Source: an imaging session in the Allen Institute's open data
# A three-millimetre twitch recruits most inhibitory cells in the top layers of visual cortex

For most of this session the mouse sat and watched films. Every so often it gave a small jerk that rocked its running wheel by about three millimetres. Averaged over many such twitches, 70% of the inhibitory neurons recorded in its primary visual cortex were excited. In the resting animal, movements short of running, chiefly the longer ones, accounted for as much of the overall rise and fall of inhibitory activity as the film did.

The effect of a twitch was not fixed. For an hour it tended to excite a set of strongly visual inhibitory cells. In the last ten minutes, twitches of similar size suppressed those cells instead.

## The circuit and the experiment

Inhibitory interneurons are a minority of cortical neurons, but they control when and where the excitatory majority can respond. Other work divides them into a few families. Parvalbumin (PV) cells inhibit cell bodies, and somatostatin (SST) cells inhibit dendrites. VIP cells mainly inhibit other interneurons, and neurogliaform cells, common in layer 1, spread a slow, diffuse inhibition. With a visual stimulus present, running raises the activity of VIP, SST and PV cells alike (Pakan et al., 2016, PMC5030095). Finer subtypes differ widely, however, and some are most active when the animal is least aroused (Bugeon et al., 2022, PMC9279161).

Here a five-month-old female mouse carried the calcium indicator jGCaMP8s in inhibitory neurons of all families, with no label to tell them apart. A two-photon microscope followed eight planes, 40 to 320 µm deep, about eleven times a second. They span layer 1 to roughly the bottom of layer 2/3 in a column 400 µm wide, and yielded 446 distinct cell bodies. Responses below are percentage changes in fluorescence, an indirect and somewhat slow measure of firing. Light from the surrounding mesh of fibres, the neuropil, has been subtracted unless stated otherwise.

The session is a passive one within a learning study, with no task or reward. Over 76 minutes the head-fixed mouse saw 55 clips once each and, in the middle, one 81-second film twenty times. All but one of the cells followed that film more consistently than chance. The mouse ran for 16% of the session, mostly in the first ten minutes and in one 6.4-minute run of about 100 metres. By luck, that run covered almost all of showings four to eight, so the same cells saw the same film before, during and after it.

## A twitch recruits seven cells in ten

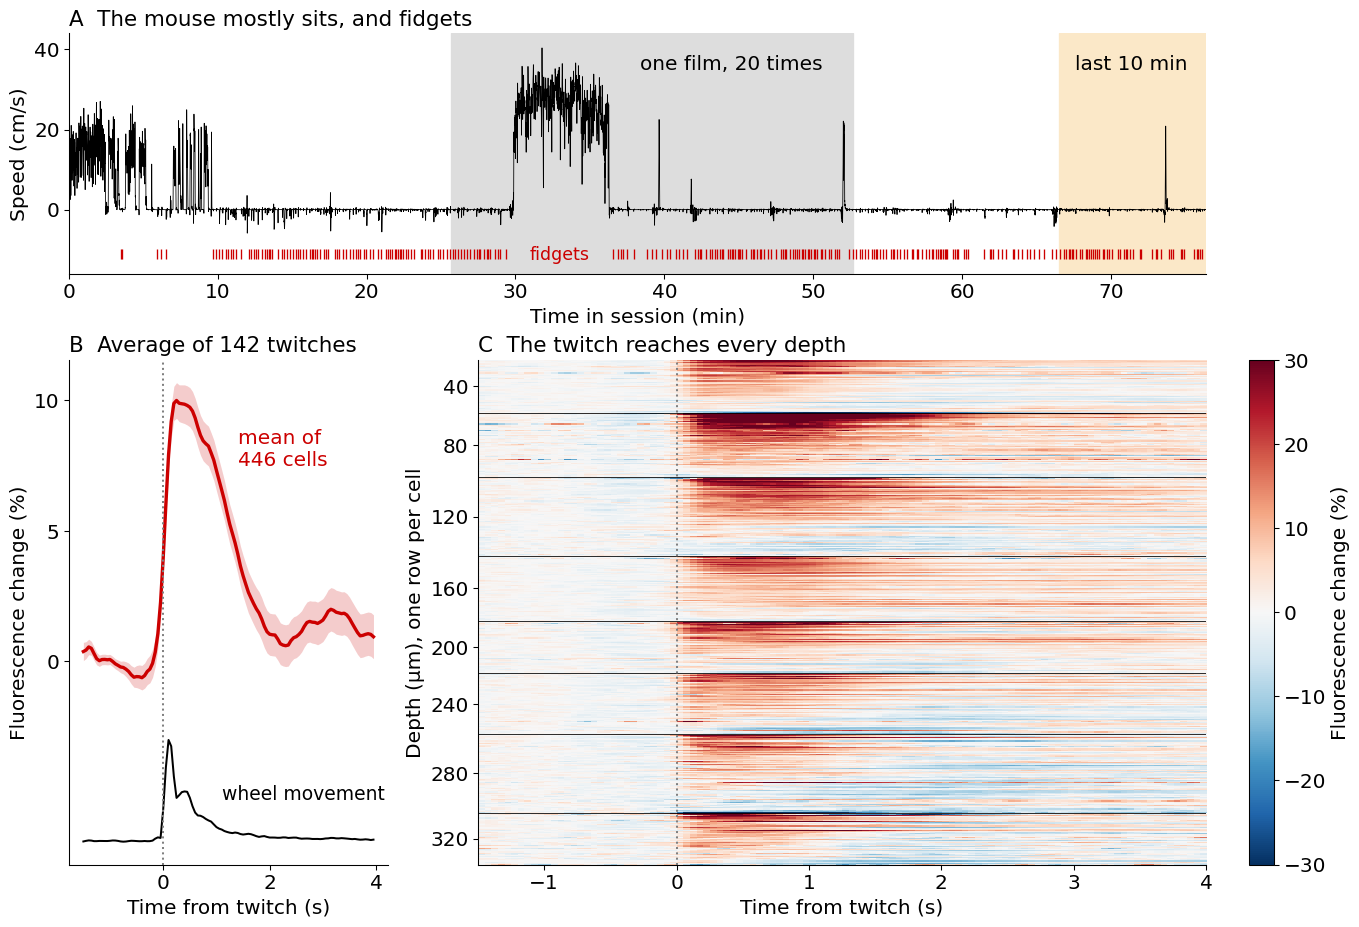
Between runs the mouse made 290 fidgets, wheel movements that never became locomotion, at 4.5 per minute (panel A). The 142 that lasted under a second are called twitches here. They were stereotyped: the median one lasted 0.3 seconds and displaced the wheel by 3 mm, and 92% began with a backward push.

Twitches excited 311 of the 446 cells and suppressed only about 5%, judged against randomly shifted times. The average cell brightened by 8.7% over the first second and took about two seconds to recover (panel B). For comparison, the start of a running bout gave 19%, and the cut from one clip to the next gave 2%. At every depth, between 52% and 88% of cells were excited (panel C). The neuropil brightened too, by about 7%, but even a heavier subtraction of it left 60% of cells excited.

Movement shapes much of the activity at rest. In the twelve showings with no running at all, wheel movement predicted 34% of the variance in the population's mean activity, the film predicted 29%, and the two together about 65%. Longer fidgets and bouts of shuffling carried nearly all of movement's share, and twitches alone predicted only 2%. The balance reverses in single cells, where the film predicted a median of 25% and movement 9%. Cells prefer different moments of the film, so their visual responses partly cancel in the sum, whereas movement pushes most of them the same way at once.

The film did not seem to trigger the movements, which coincided across showings no more often than chance. Nor does a jolt of the brain explain the response well. The focus drifted during the session, changing the resting brightness of half the cells more than 1.5-fold. Some came into view and others faded, and a vertical jolt should push those two sets in opposite directions. Twitches excited most cells of both sets, 80% and 66%.

One possible source is the brain's arousal system. Axons releasing acetylcholine and noradrenaline in the cortex are known to become active with even brief facial twitches (Collins et al., 2023, PMC10238096). Eye movements could contribute too, since they both shift the image and bring a non-visual signal from the thalamus (Miura and Scanziani, 2022, PMC9534749). This recording cannot separate those routes.

## Four groups divide body and film between them

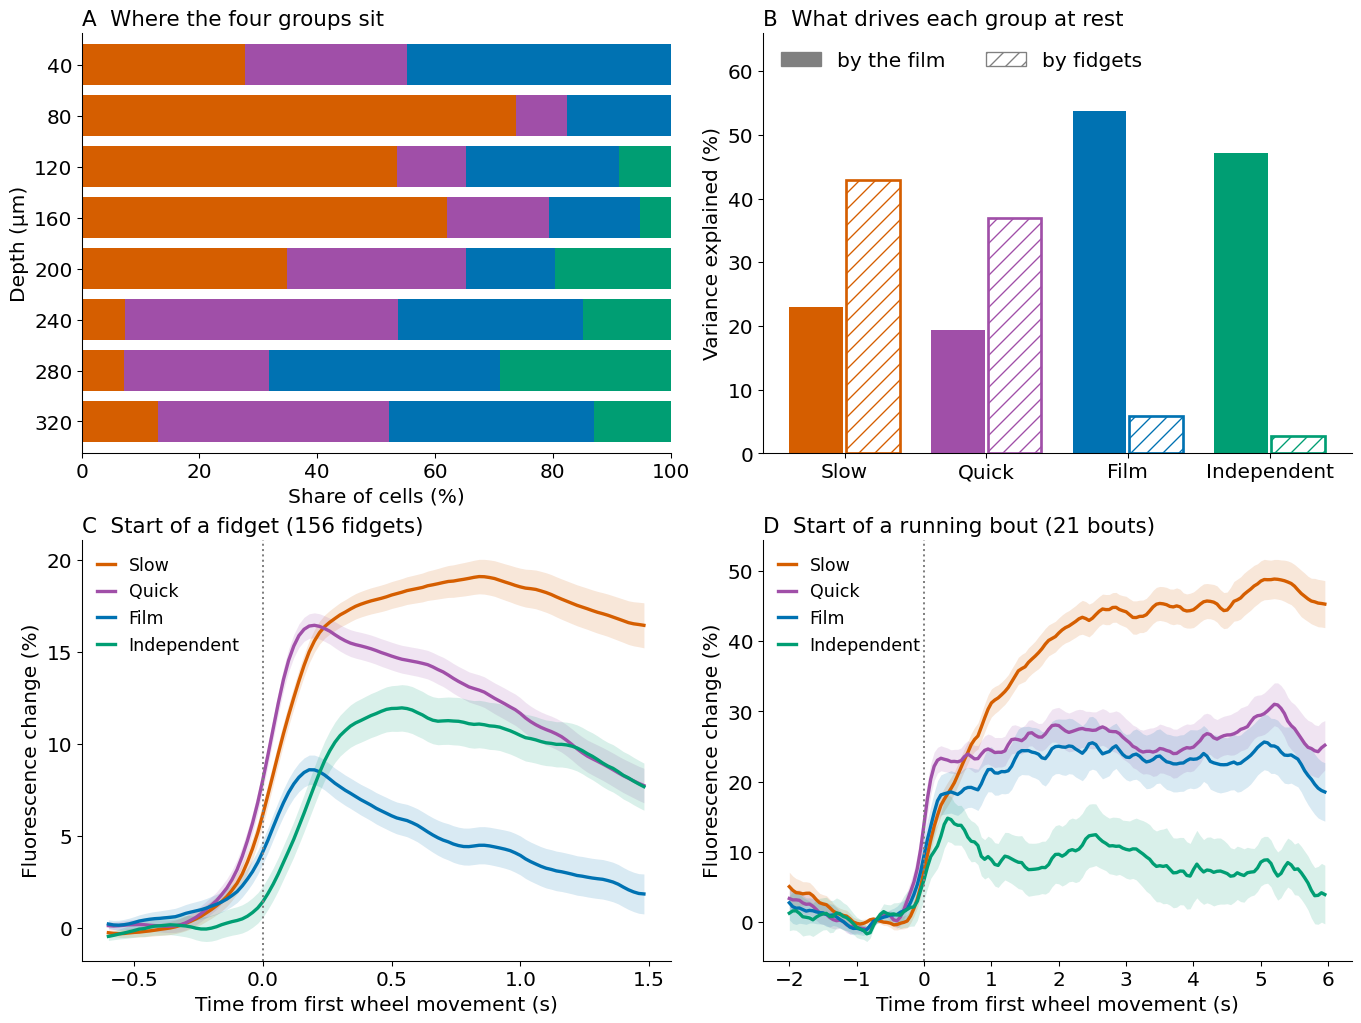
Sorted by how they fluctuated together in the first 26 minutes, the cells fall into four loose groups. In their mean activity, two groups mainly follow the body and two mainly follow the film.

The 159 slow cells keep climbing for seconds once the mouse starts to run. They occupy a distinct band, making up 63% of the cells at 80 to 160 µm but only 9% at 240 µm and below (panel A). The 110 quick cells lie mostly deeper and jump at the start of a movement. In the showings without running, fidgets predicted 43% of the variance of the slow group's mean activity and 37% of the quick group's. The film predicted only 23% and 19% (panel B). Taken singly, these cells are still visual. The median slow cell followed film and fidgets about equally (20% and 19%), and the median quick cell favoured the film (22% against 9%).

The 125 film cells show the opposite balance as a group, with 54% predicted by the film and 6% by fidgets. They are common both in the deep planes and at 40 µm, in layer 1, where they form 45% of the cells. The 52 independent cells also follow the film (47%, against 3% for fidgets), and none lies above 120 µm. They stand apart from the network's shared fluctuations. With the film response removed, their correlation with cells of other groups is about 0.1, whereas slow cells correlate with each other at 0.44.

The groups intermingle across the field, and their shared fluctuations are not local. Cells more than 250 µm apart were almost as correlated as near neighbours, 0.26 against 0.29. The boundaries between groups are soft: a fresh sorting on the last 24 minutes put 46–72% of cells in the same group, depending on how they were sorted, against about 30% by chance. In the sorting shown, slow cells held together best, at 94%, and quick and film cells worst, at little over half.

Their identities are guesses. Cell size helps little: slow cells are about 12 µm across and quick and film cells 14–15 µm, but within one plane the groups differ by under 1 µm. Shallow position and a strong response to running suggest that many slow cells are VIP cells. The deep quick and film cells may be largely PV cells, and the film cells of layer 1 may be neurogliaform. The independent cells could be SST cells, although their weak response to running fits only some SST subtypes.

## The cells rise with a movement but do not foretell it

The groups join a movement almost together and differ more in how long they stay up (panel C above). Across 156 fidgets between the sorting period and the last ten minutes, quick cells began to rise about a tenth of a second before the wheel turned. Quick and film cells were halfway to their peak just as it started, and both peaked within 0.2 seconds. Slow cells reached halfway about 50 ms later and then held a plateau for about a second, or less after a brief twitch. Independent cells came last, about 140 ms behind the quick cells. Both delays are uncertain, because they shrink to 20–40 ms without neuropil subtraction.

The lead over the wheel amounts to a single imaging frame, and the face or trunk may well move before the wheel does. Further back there was no build-up. One second before a fidget the population was about 1% dimmer than during comparable stillness. Its pattern at that time predicted little better than chance, if at all, whether the coming movement would be a twitch or would last over two seconds.

These interneurons therefore seem to be informed of a movement as it begins. Their time courses suggest two inputs: a fast excitation shared by most cells, and a slower one that accumulates in the slow cells while movement continues (panel D above). Differences in how cells handle calcium could also stretch the slow response.

## Late in the session, a twitch has the opposite effect

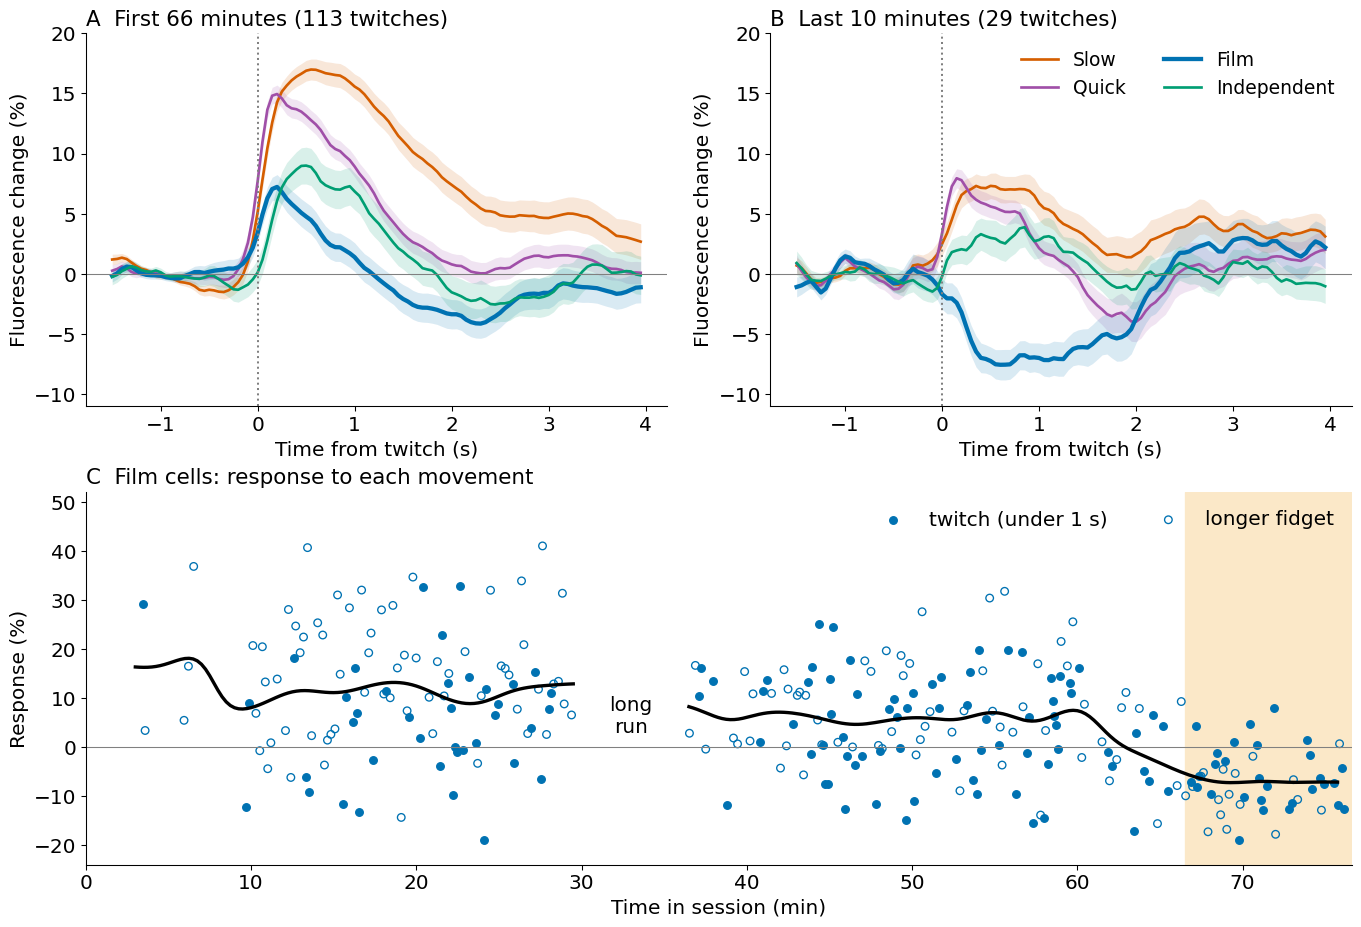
For the first 66 minutes, a twitch raised the film cells by an average of 4.4% over the following second, after which they dipped below baseline (panel A). In the last ten minutes the rise was gone. They fell by 5.9% and stayed down for about two seconds (panel B). The change began shortly after the one-hour mark and lasted to the end (panel C).

The mouse was moving about as often as before, and its twitches were of similar size. The late period was singled out after the fact, but the longer fidgets, a separate set of movements, show the same reversal. Film cells fell after 17 of 18 late ones, against 19 of 130 earlier ones. These late fidgets were smaller, but earlier ones of matching size still raised the film cells by 7%.

The rest of the circuit changed too. The twitch response of slow cells dropped from 15% to 7%, and that of quick cells from 12% to 6%. For equal numbers of twitches, the share of all cells detectably excited fell from 52% to 28%, and the share suppressed rose from 1% to 17%. Yet the cells largely kept their order from most to least excited, with a correlation of 0.69 between early and late responses. The whole distribution slid downward, and the film cells, already at the bottom, crossed zero.

Drifting focus is an unlikely cause, since film cells of steady brightness reversed just as much, from +4.7% to −5.0%. Neuropil subtraction enlarges the dip, which is only 1–3% for the whole group without it, but does not create it. The twenty film cells that stood out most from their background went from +5.5% to −2.8% with no subtraction at all.

One reading is that a twitch always delivers both a broad excitation and a suppression aimed at film cells, and that the excitation weakens as the mouse grows drowsy. Consistent with a change of state, ongoing fluctuations in the other three groups shrank by 30–45% in those last minutes. There is also a partial precedent: putative PV basket cells are most active in the synchronized, low-arousal state and are suppressed when the cortex leaves it (Bugeon et al., 2022). A late twitch might briefly rouse the cortex and so quiet them, although the film cells were no brighter between movements in those minutes. No pupil or eye measurement was available, and the late clips were different from the earlier ones. A mouse that began to squint or blink with each twitch could produce a similar dip in its most visual cells.

## A long run lifts the slow cells and makes all four groups more reliable

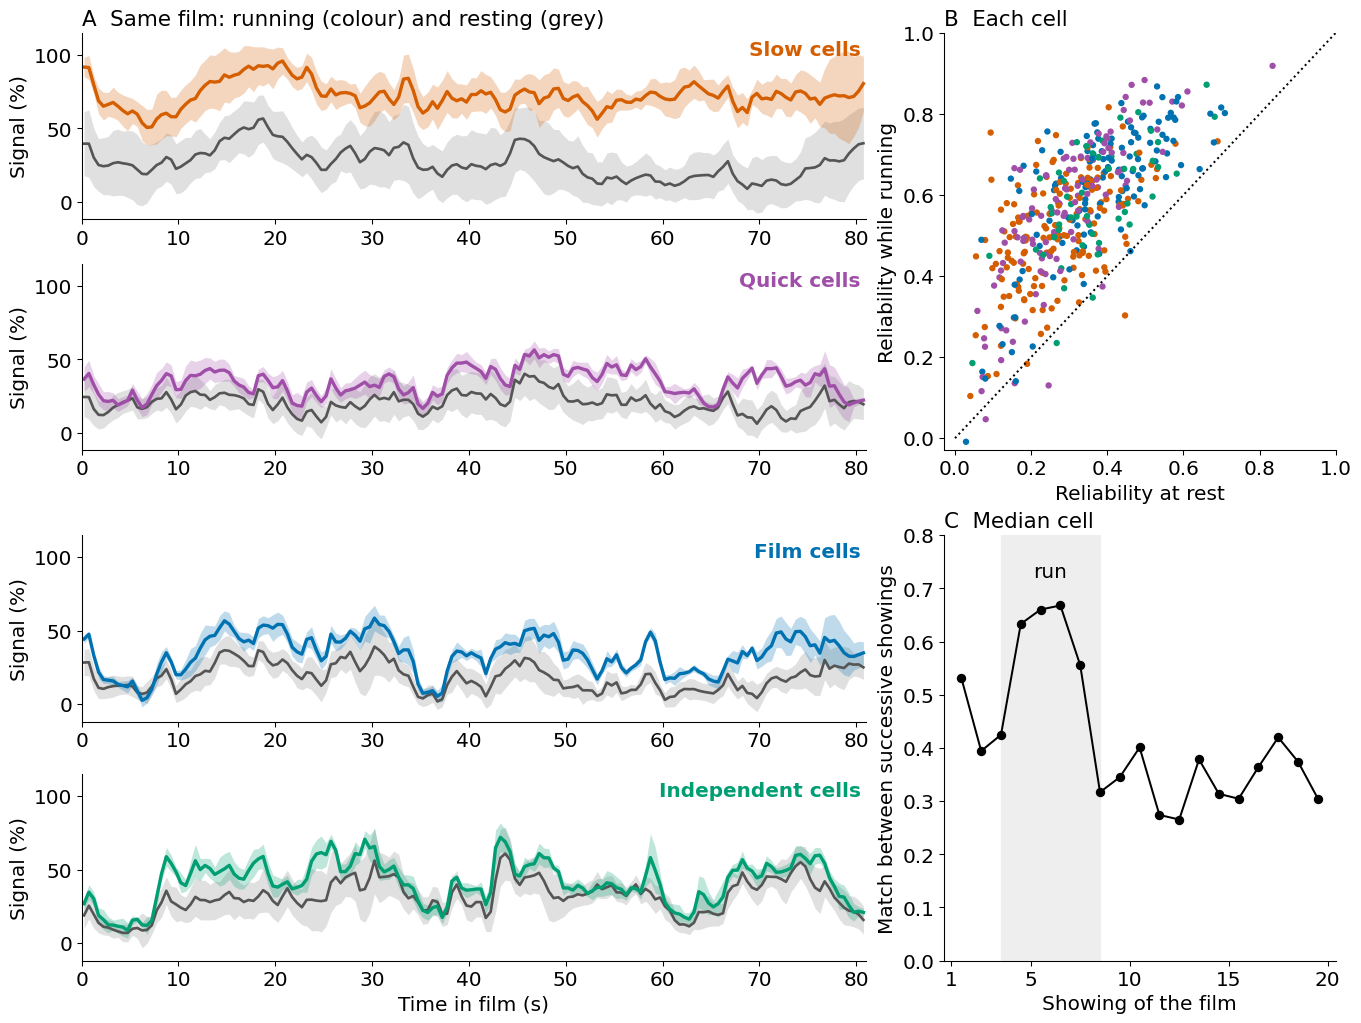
The long run had two separable effects. The first was on the level of activity (panel A, where bands show the spread across showings). Compared with the three showings on either side, the median slow cell was 31% brighter, and 94% of slow cells exceeded both their earlier and their later level. The median quick cell gained 12%, the median film cell 10% and the median independent cell roughly nothing. Panel A, which sets group means against all the resting showings, shows a modest lift even in that last group. Running also seems to have shifted the focus slightly, but slow cells of steady brightness gained the same 31%.

The lift therefore depended on depth. It reached 22–30% at 80 to 160 µm and fell to 8% at 280 µm and 1% at 320 µm. The gradient was shallower without neuropil subtraction, running from 21% at 160 µm to 7% at 320 µm, and similarly shallow among cells of steady brightness. Cell group mattered even at matched depth: between 120 and 200 µm, slow cells gained 35% and film cells 11%.

Slow cells rode on a raised floor throughout the film. The film group instead grew taller peaks while its deepest troughs stayed near the resting level. One guess is that slow cells receive a steady drive of their own during running, perhaps from acetylcholine, while film cells inherit amplified visual responses from the excitatory cells around them.

The second effect was on reliability, the correlation between a cell's responses to two showings. It rose in 98% of cells, from a median of 0.32 at rest to 0.58 (panel B). Even the independent cells, whose level changed least, went from 0.36 to 0.59. The correlation between cells' trial-to-trial fluctuations fell from 0.25 to 0.10. Given equal numbers of reference showings, the population's pattern on a single showing identified which of the film's 81 seconds was on screen 91% of the time during running, against 53% at rest.

Reliability rose when the run began and fell as soon as it ended, so gradual familiarity with the film does not explain it (panel C). Rest was not uniform, however. Reliability averaged 0.44 before the run and reached 0.53 for the first two showings, perhaps because a new film held the mouse's attention. Likewise, the film-locked part of the median cell's response during running was only about a tenth larger than before the run, but about 45% larger than after it. Better reliability during running, even without more activity, is known from other recordings in mouse visual cortex (Christensen and Pillow, 2022, PMC8967903). Here it extends to nearly the whole inhibitory population.

Part of the explanation is that a resting cortex is repeatedly jolted by fidgets, while a running one stays in a single state. Discounting fidgets lowered the shared fluctuations at rest from 0.25 to 0.14, most of the way to the running value. But it raised reliability only to 0.36. Running seems to add something further, perhaps stronger visual drive or a steadier gaze.

## Preferences bend with state and mostly return

Each cell has its own profile of preferred moments in the film, and the profiles of two different cells correlated at only about 0.2 on average. For the 390 cells reliable enough to compare, profiles were stable once trial-to-trial noise was allowed for. The six showings after the run matched the final six at a median of 0.98, where 1 means no change. The first three matched the final six, some twenty minutes later, at 0.85, and only 5% of cells fell below 0.5. Cells that drifted most in focus were no less stable than the others.

Running altered the profiles at least as much as time did. The running showings matched the three just before at 0.82 and the six just after at 0.77. Slow cells changed most between running and rest, matching at 0.68 against about 0.8 in the other groups. Fixed wiring probably sets which scenes drive each cell, with state reweighting those inputs, most of all in the cells most tied to the body. A different eye position during running could also contribute.

## What this session adds

These results come from one column of cortex in one mouse, with one long run and one late change of state. The excitatory cells were not visible, so the consequences for them are unknown.

Within those limits, inhibitory cells in the upper layers carry two overlapping signals. One, widely shared and strongest in cells near the top of layer 2/3, follows whether and for how long the body is moving. The other follows the scene, reaches nearly every cell and differs from one to the next. A mouse that is merely sitting engages the first signal several times a minute, and what such a movement does to the most visual cells can reverse within a single session.

